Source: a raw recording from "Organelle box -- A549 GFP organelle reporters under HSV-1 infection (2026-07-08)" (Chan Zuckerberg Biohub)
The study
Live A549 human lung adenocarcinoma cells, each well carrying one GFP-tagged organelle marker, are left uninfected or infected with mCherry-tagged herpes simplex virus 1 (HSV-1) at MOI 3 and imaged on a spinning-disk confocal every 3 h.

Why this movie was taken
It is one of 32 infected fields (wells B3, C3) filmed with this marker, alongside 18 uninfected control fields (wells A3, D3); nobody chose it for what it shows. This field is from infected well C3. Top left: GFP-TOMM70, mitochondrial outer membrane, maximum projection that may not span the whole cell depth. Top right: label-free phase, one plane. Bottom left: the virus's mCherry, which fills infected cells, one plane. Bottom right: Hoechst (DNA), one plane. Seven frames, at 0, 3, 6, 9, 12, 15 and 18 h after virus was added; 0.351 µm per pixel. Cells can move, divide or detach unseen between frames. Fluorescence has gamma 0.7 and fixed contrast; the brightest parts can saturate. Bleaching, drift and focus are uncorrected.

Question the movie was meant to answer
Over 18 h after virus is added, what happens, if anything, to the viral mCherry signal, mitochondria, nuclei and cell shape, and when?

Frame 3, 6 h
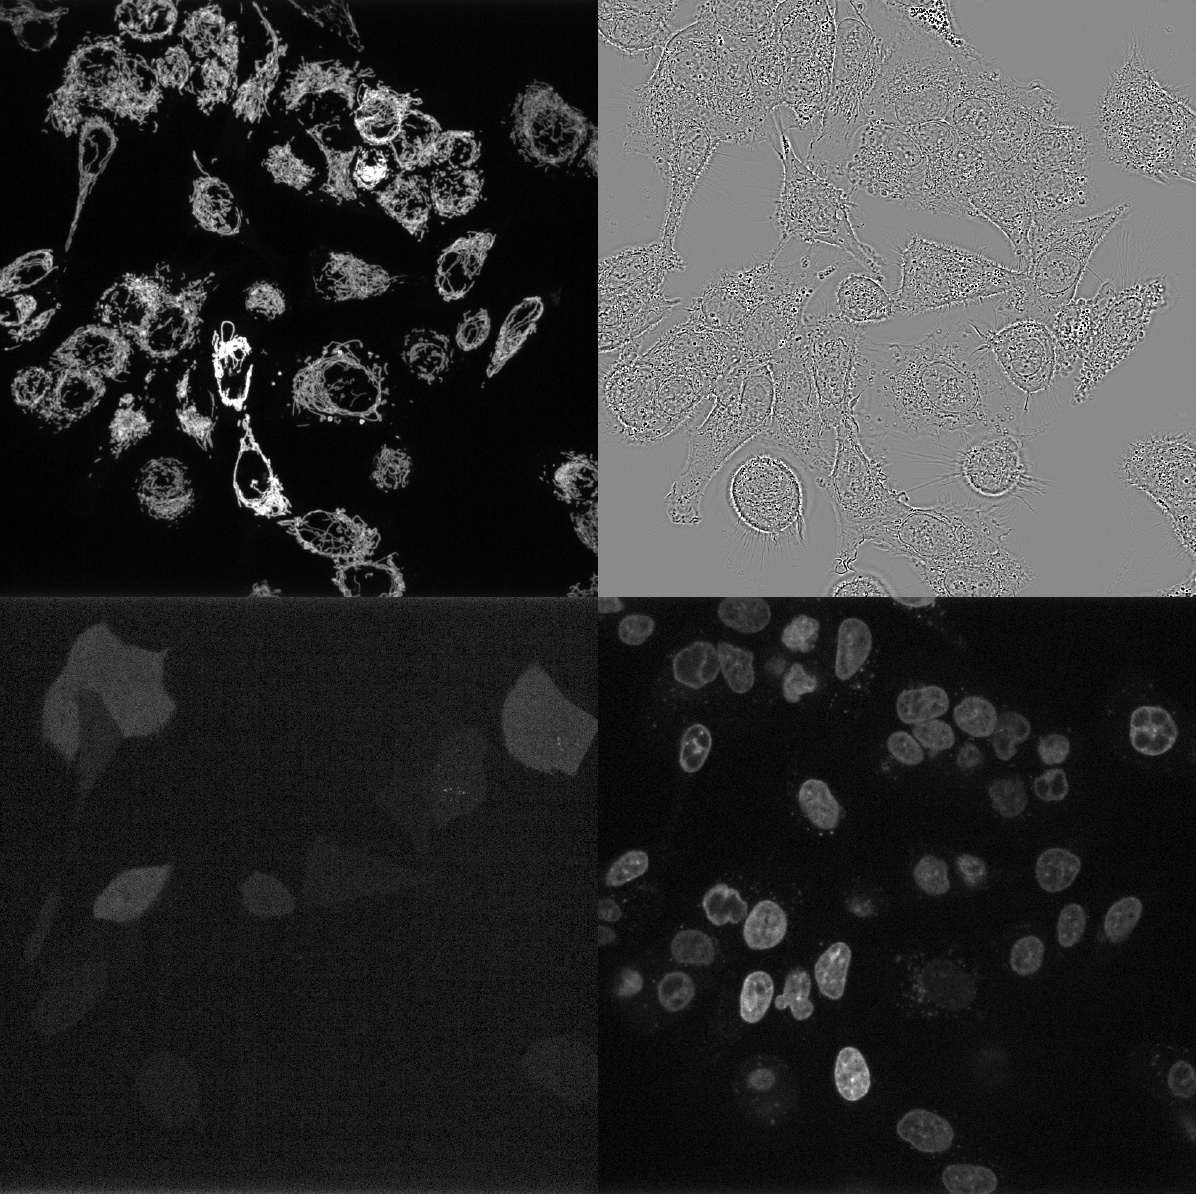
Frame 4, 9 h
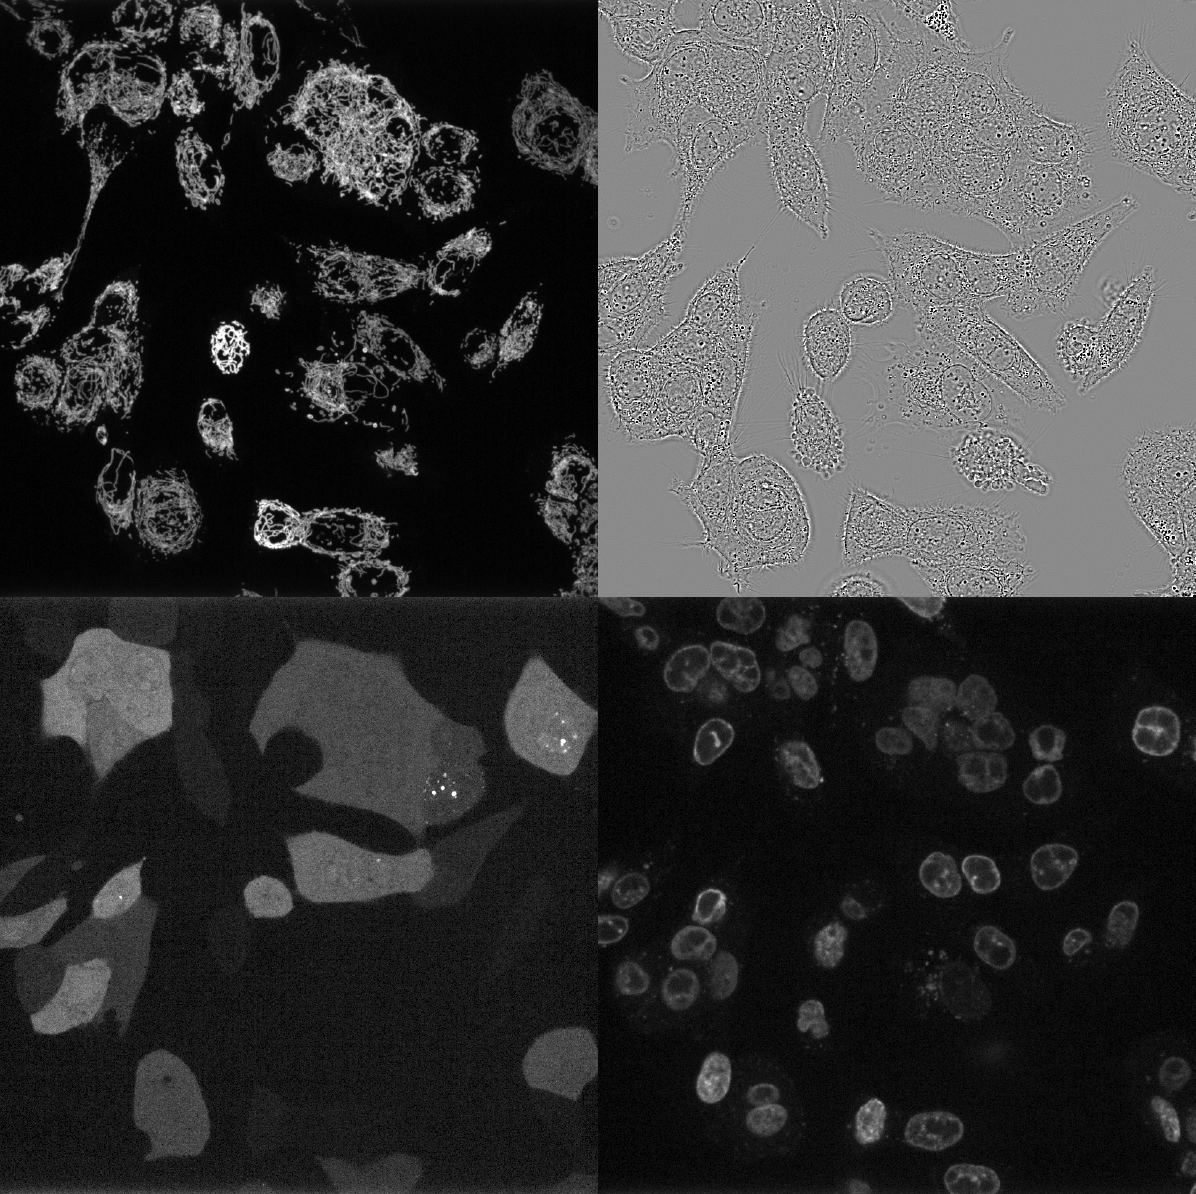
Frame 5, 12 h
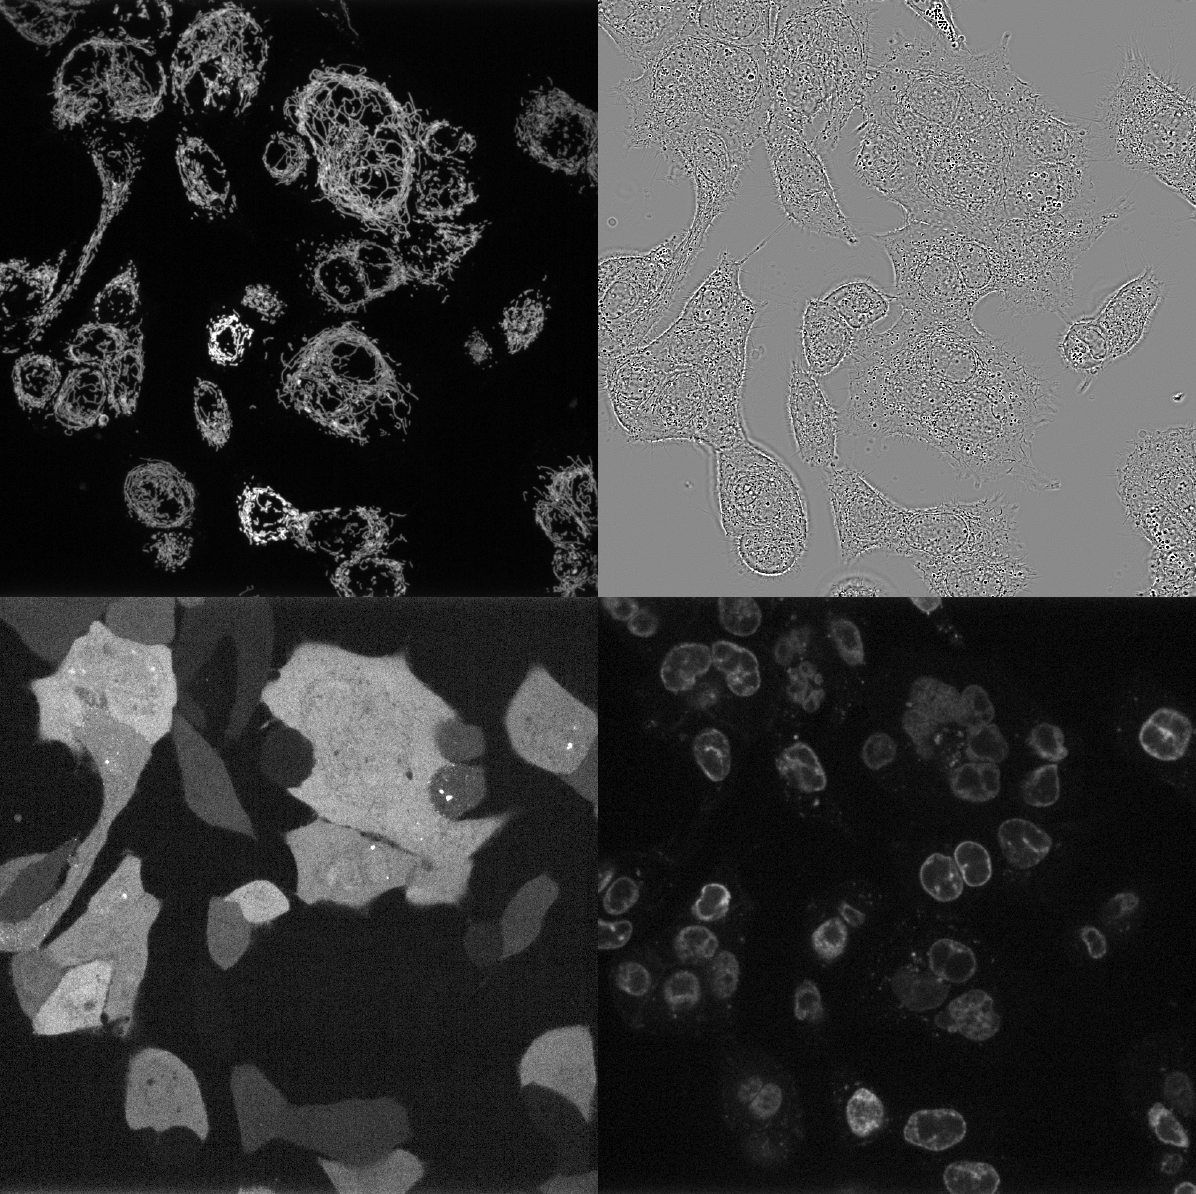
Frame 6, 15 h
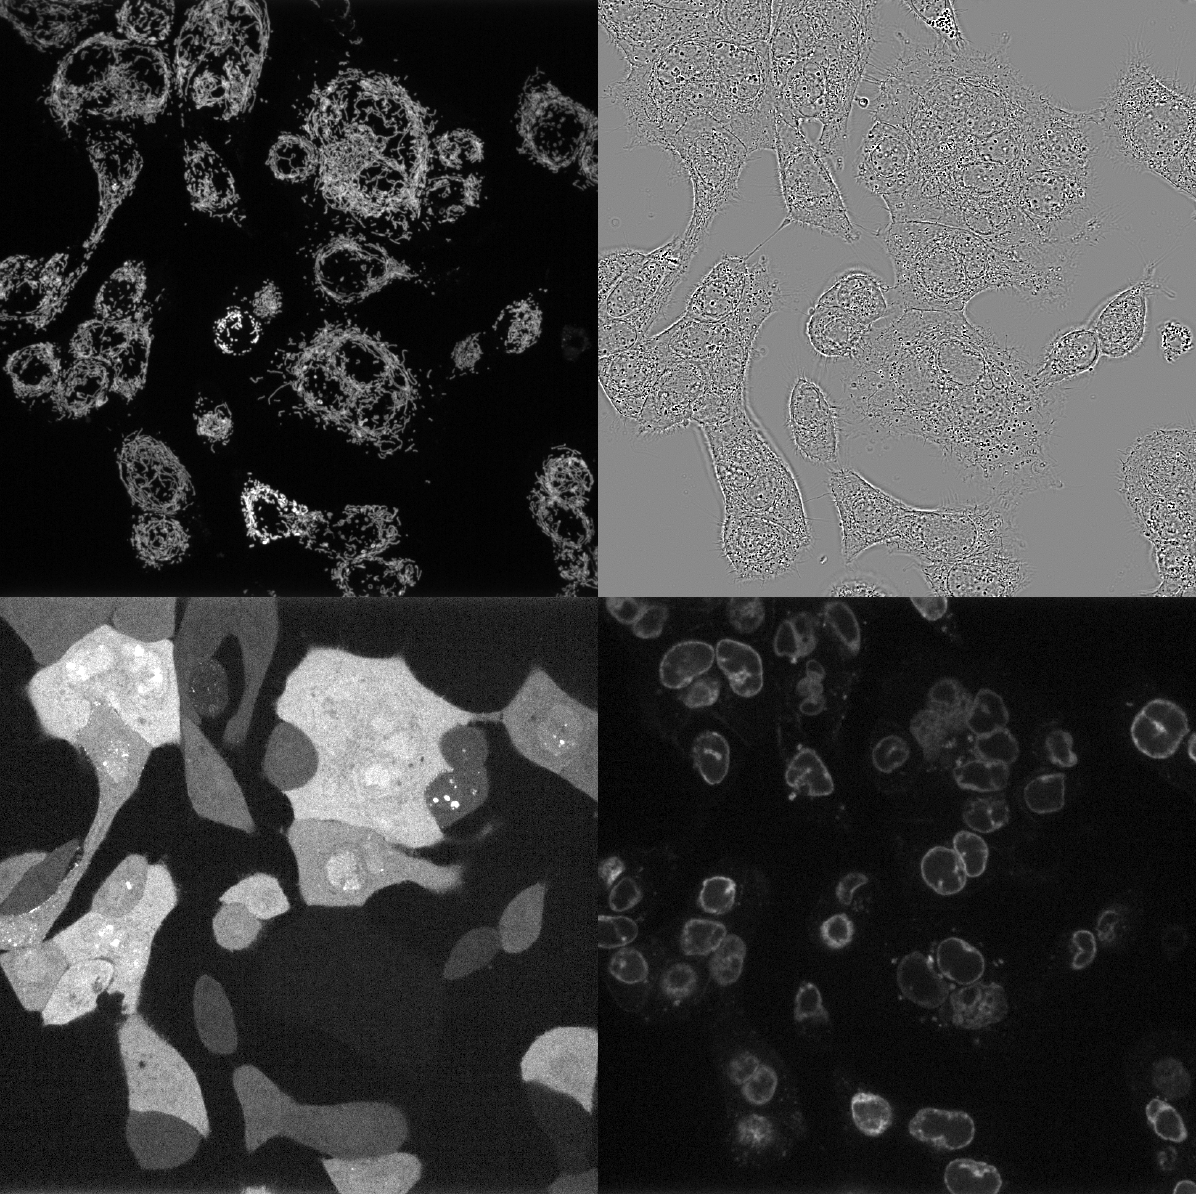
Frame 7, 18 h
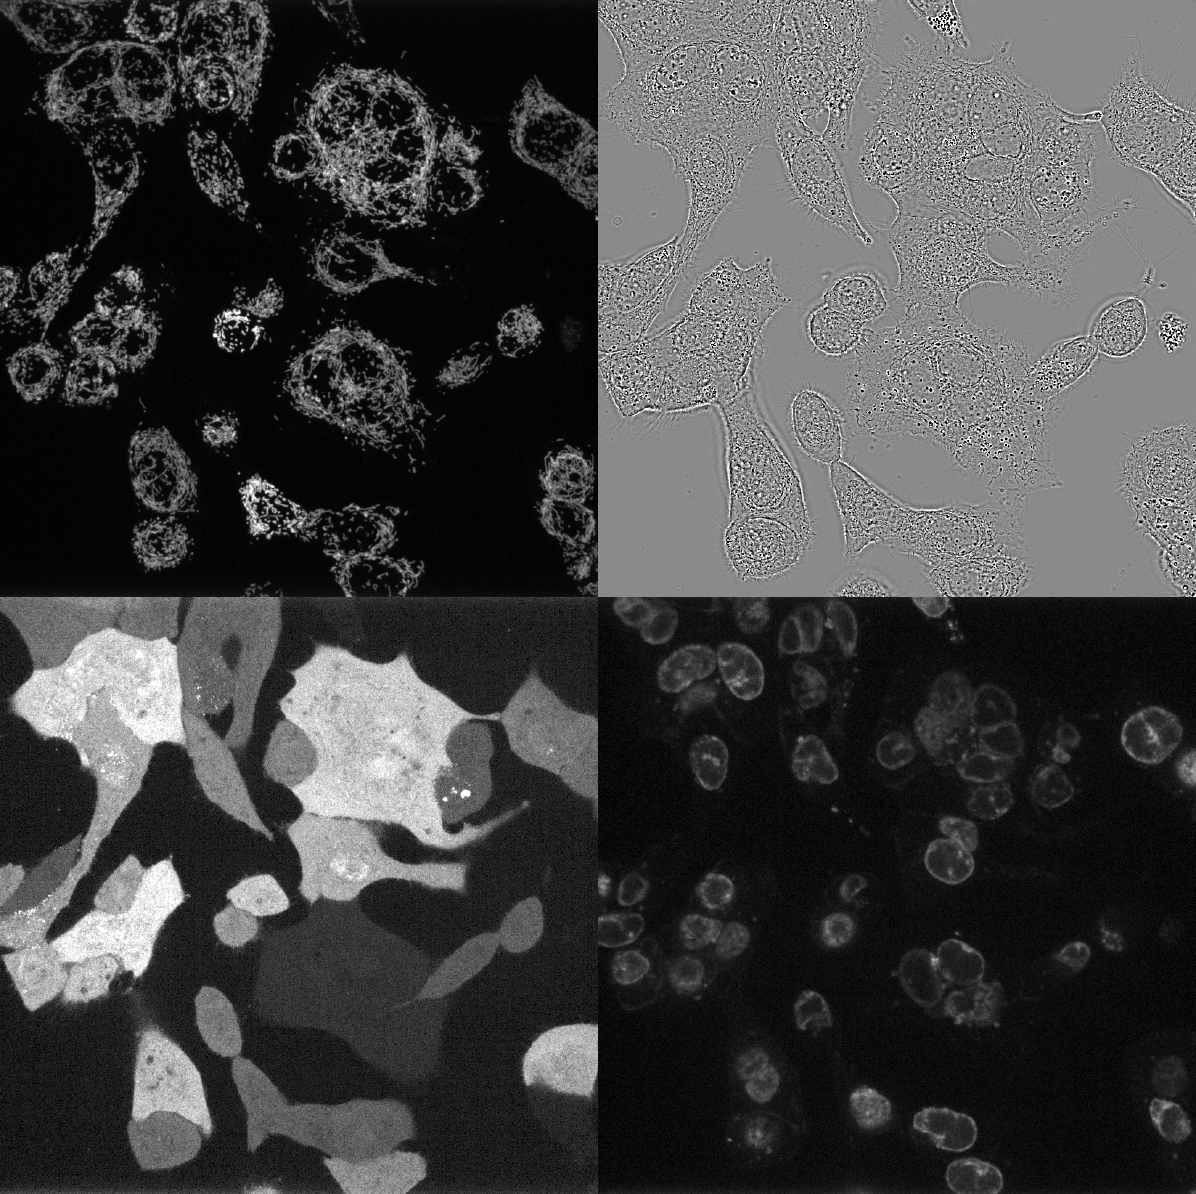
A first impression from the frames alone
Two neighbouring multinucleate cells differ greatly in viral output. Seen: the large syncytium is dimmer than the upper-left cells and the cell beneath it at 9 h, then rises steeply to be among the brightest by 15 h. The central sheet, apparently fused by 12 h, stays near background until 18 h and then reaches only roughly a tenth of the syncytium's level, although its nuclei are already cleared at 15 h. Inference: fusion alone does not set output. Pooling of genomes and viral activators could speed one syncytium, while dilution, late infection or a block between replication and reporter expression could hold back the other. Replication outrunning the reporter is the less expected reading.

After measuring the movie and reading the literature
Virus-remodelled nuclei can stay nearly reporter-dark
Two neighbouring fused cells in the same dish made very different amounts of the herpesvirus's red reporter, but single unfused cells with virus-type hollow nuclei can be just as dim, so the difference looks like ordinary variation between infected cells rather than an effect of fusion; one hollow nucleus showed no measurable red at all.

Staining for viral proteins and new DNA, z-stacks of mCherry and a membrane marker are what this claim needs; none exists in these movies, so cause and replication remain untested.

What is seen: two neighbouring multinucleate cells differ greatly in reporter. After undoing display gamma, the upper syncytium measures 136, 433, 646 and 644 units above background at 9, 12, 15 and 18 h; the central three-nucleus sheet 18 at 15 h and 61 at 18 h, about one eleventh. Per nucleus the gap is still about 5-7 fold at 18 h. Saturation is negligible and both cells share each frame, so bleaching and display scaling cannot make it. The mCherry is a single plane, not a projection, so the flat sheet may be somewhat underestimated. Two corrections: the sheet is already faintly visible at 15 h, and only two of three nuclei are cleared then.

The first reader missed that one founder nucleus was already bilobed and emptied at 9 h, before merging, with mCherry indistinguishable from empty areas. Published live imaging links this look to enlarged replication compartments. A dark-void measure found 0 of 501 control nucleus-frames and 0 of 268 early infected ones, but 27 of 132 infected nuclei at 9 h. Of those 27, this founder alone lacked measurable mCherry (below 6; 2 below 12). At a stricter void threshold it drops out and none of 16 is dark. Reporter-dark clearing is therefore one nucleus, threshold-sensitive, seen at one time before merging.

A weaker pattern does repeat. Three unfused cells, in the main field, a second field of its well and one field of another well, have emptied nuclei and stay at about 25-60 units at 18 h, against field medians of 320-420. So fusion and dilution are not needed for a dim, cleared cell. The late, dim two-nucleus cell in another field probably divided rather than fused.

The bright syncytium's rise is steep: three of the seven largest 9-12 h gains among 102 links are its own nuclei. But two other cells rise more, so acceleration by pooled genomes is neither shown nor excluded. Also against a decoupling story, 25 of 27 cleared nuclei at 9 h carry reporter, so the two usually go together.

Best reading (about 75%): ordinary variation in onset and level, inherited from the founders. Nearest opened paper: reporter level tracks genome number in single cells; timing variability is also published. The record has no paper and does not name the promoter. What remains new is small: one pair of syncytia traced to their founders, one of them cleared yet dark.

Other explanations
1. Replication running ahead of the reporter, or a weak or damaged reporter cassette, in the sheet's founder: about 35% as a contributor, compatible with the main explanation. For: 1 of 27 cleared nuclei reporter-dark at 9 h; three unfused cleared cells that stay low. Against: n=1 for truly dark, absent at the 30% void threshold, unknown promoter.
2. Dilution by fusion: minor. The sheet spreads over about 930 um2 per nucleus against roughly 400-600, about 2-fold; the founders had no measurable mCherry to dilute; per-nucleus totals still differ 5-7x.
3. Pooling of genomes speeds the bright syncytium: not shown, not excluded. Its rise is in the top 7% of 9-12 h links, but unfused-looking cells rise as fast or faster.
4. Flat cell in a single plane: may lower the sheet's signal; about 5% as the whole explanation. Signal over its nuclei is equally low (55-64).
5. Overlap rather than fusion: about 5-10%. Even mCherry over the whole outline, gathered nuclei and one mitochondrial ring favour fusion; no membrane marker.
6. Saturation, gamma, bleaching: rejected by linearising and same-frame comparison.

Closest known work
Nearest: PMC5161387 (opened at passages). HSV-1 with CMV-promoter mCherry; fluorescence tracks viral gene expression and number of genomes initiating. Same: wide reporter spread. Differs: single cells; no nuclear clearing or syncytia; reports tight coupling.
PMC10901367 (opened at passages): dual-reporter HSV-1; onset 1.25-16 h in neurons, early/late reporter timing weakly correlated (R2 0.23). Differs: no chromatin readout or fusion.
PMC6832731 (opened at passages): chromatin marginalisation concurrent with enlarged replication compartments, live Hoechst plus EYFP-ICP4. Supports the proxy; no reporter-dark cells described in the passages read.
PMC7948757 (opened at passages): ICP0/gC dual reporter, mixed stages at MOI 3; no fused-cell comparison seen.
PMC6570482 (opened at passages): extreme single-cell variability. PMC10374626 (opened at passages): fixed-cell HSV-1 heterogeneity including replication compartments, includes A549.
PMC13556964 (not opened, search result only): review of syncytial HSV-1.
Left as new: reporter kinetics of two neighbouring HSV-1 syncytia followed back to their founders, with one founder cleared but reporter-dark. Searches 15, 19, 28, 32 found no such comparison; they cover open titles and abstracts only.

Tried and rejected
Rim/centre above 1.15 as clearing: controls give 0-6 false positives per frame; 1.4 still gives 1 in each control movie; replaced by the void test, 0 of 501 in controls. A 12 h hit at (328,373) is a segmentation error across touching nuclei; it is also the only 'void and mCherry below 12' hit at 12 h, so that count is really zero. Nucleus (335,533) at 9 h (mCherry 8) is only partly cleared and brightens by 12 h. Unique acceleration in the syncytium: tested, not found. The two-nucleus cell in B_3_14 was considered as a second dim syncytium but probably divided. Needed but not possible here: ICP4/ICP8/new-DNA staining, mCherry z-stacks, a membrane marker.

